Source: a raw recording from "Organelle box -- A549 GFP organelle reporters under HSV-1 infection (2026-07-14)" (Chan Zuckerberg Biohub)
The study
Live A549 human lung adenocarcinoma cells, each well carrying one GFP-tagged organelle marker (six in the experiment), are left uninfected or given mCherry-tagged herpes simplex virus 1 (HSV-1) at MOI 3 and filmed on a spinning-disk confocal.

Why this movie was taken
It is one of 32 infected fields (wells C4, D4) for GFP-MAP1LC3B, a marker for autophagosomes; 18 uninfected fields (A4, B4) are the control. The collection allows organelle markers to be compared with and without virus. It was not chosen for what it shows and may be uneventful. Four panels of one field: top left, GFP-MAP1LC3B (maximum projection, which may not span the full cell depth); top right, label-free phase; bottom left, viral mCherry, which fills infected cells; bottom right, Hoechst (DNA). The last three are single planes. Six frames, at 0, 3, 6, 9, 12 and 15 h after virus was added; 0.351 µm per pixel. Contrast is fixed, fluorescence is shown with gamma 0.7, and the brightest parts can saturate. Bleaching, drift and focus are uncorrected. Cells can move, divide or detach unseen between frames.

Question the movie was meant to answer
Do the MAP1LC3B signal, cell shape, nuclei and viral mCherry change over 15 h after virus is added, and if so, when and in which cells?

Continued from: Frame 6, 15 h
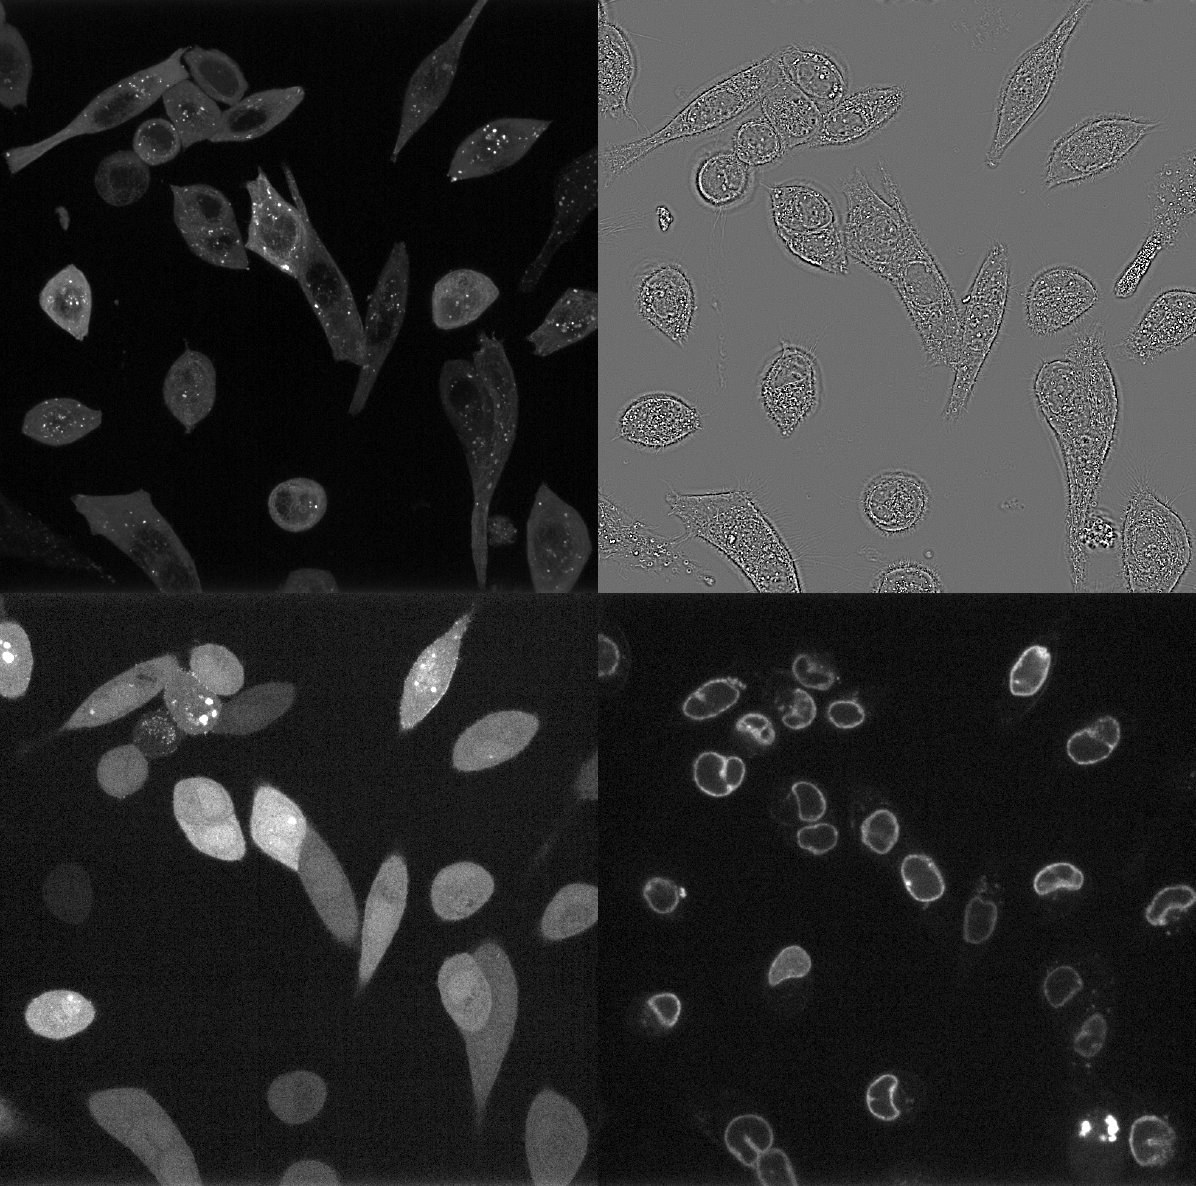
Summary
LC3B is lipidated onto autophagosomes, whereas HSV-1 takes over the nucleus to express and copy its genome. At 0 h the A549 cells were spread, with uneven LC3B puncta and no viral mCherry. By 3 h many had contracted and one looked apoptotic, while mCherry was just detectable in about four cells. Viral expression reached about fifteen cells by 6 h, about twenty by 9 h and nearly all by 12 h. The first expressing spindle already had rimmed DNA at 3 h. By 9 h many nuclei had changed from textured chromatin to a thin rim, some with septa, around Hoechst-poor spaces, probably viral replication compartments; by 15 h some of these spaces looked larger and simpler. Cell cover fell from 51% of the field to 28% at 6 h and stayed low, although several cells partly re-extended by 12 h despite expressing virus. LC3B puncta rose in some cells and fell in others. One oval left of centre kept even chromatin and no mCherry at 15 h, though it contracted and its nucleus became indented.

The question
Mostly. Viral expression is answered clearly: onset is staggered from 3 h, widespread by 6–9 h and nearly complete by 12 h; such spread in onset is known for HSV-1 [PMC5671993]. Nuclear change is also clear, first seen at 3 h, present in several cells at 6 h and strong at 9–15 h; three uninfected fields kept filled nuclei. It mostly accompanied mCherry, though one cell was rimmed before mCherry was detectable. Shape changed by 3 h, often before detectable mCherry. Two other infected fields also contracted, while the three uninfected fields went on spreading, to 78–93% cover by 15 h. Contraction therefore goes with virus exposure, although a component of the inoculum cannot be excluded. LC3B changed in individual cells without a consistent link to mCherry. Overall, three infected fields had about 11–17 puncta per nucleus at 9–12 h, against 6–9 in the uninfected fields, which suggests a modest excess. Cell thickness and crowding differ between them, few wells were compared and flux was not measured, so neither more autophagy nor slower clearance is shown.

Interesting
1. Reporter level and nuclear remodelling are separable. The lower round cell had septate chromatin at 9 h and stayed relatively dim through 15 h, while the left cell with dense LC3B clusters had a rimmed nucleus at 9 h, before any detectable mCherry, and stayed barely positive. Weak late expression or genome-to-genome variation could explain this. Moderate confidence, because single planes affect brightness. Test by staining ICP8 and measuring viral DNA per cell.

2. Bright mCherry bodies appeared by 6 h in the upper-right spindle and by 9 h in the upper-left edge cell and upper cluster cell, and were larger or more numerous by 15 h. They lie inside the Hoechst rim in single planes, so a nuclear site is likely. They could be assembly sites or protein aggregates. Their presence is fairly certain; their identity is not. Test with z-stacks, capsid staining and correlative electron microscopy.

3. Contraction and viral expression are separable. The oval without mCherry shrank to about half its starting area while its chromatin stayed even, and some infected cells, such as the apposed pair and their bright neighbour, became angular again by 12 h. Incoming virus or released factors might contract cells without reporter expression, and some adhesion survives expression. Confident about the shapes, unsure of the cause. Test with mock and UV-inactivated virus, filmed every few minutes with a focal-adhesion marker.

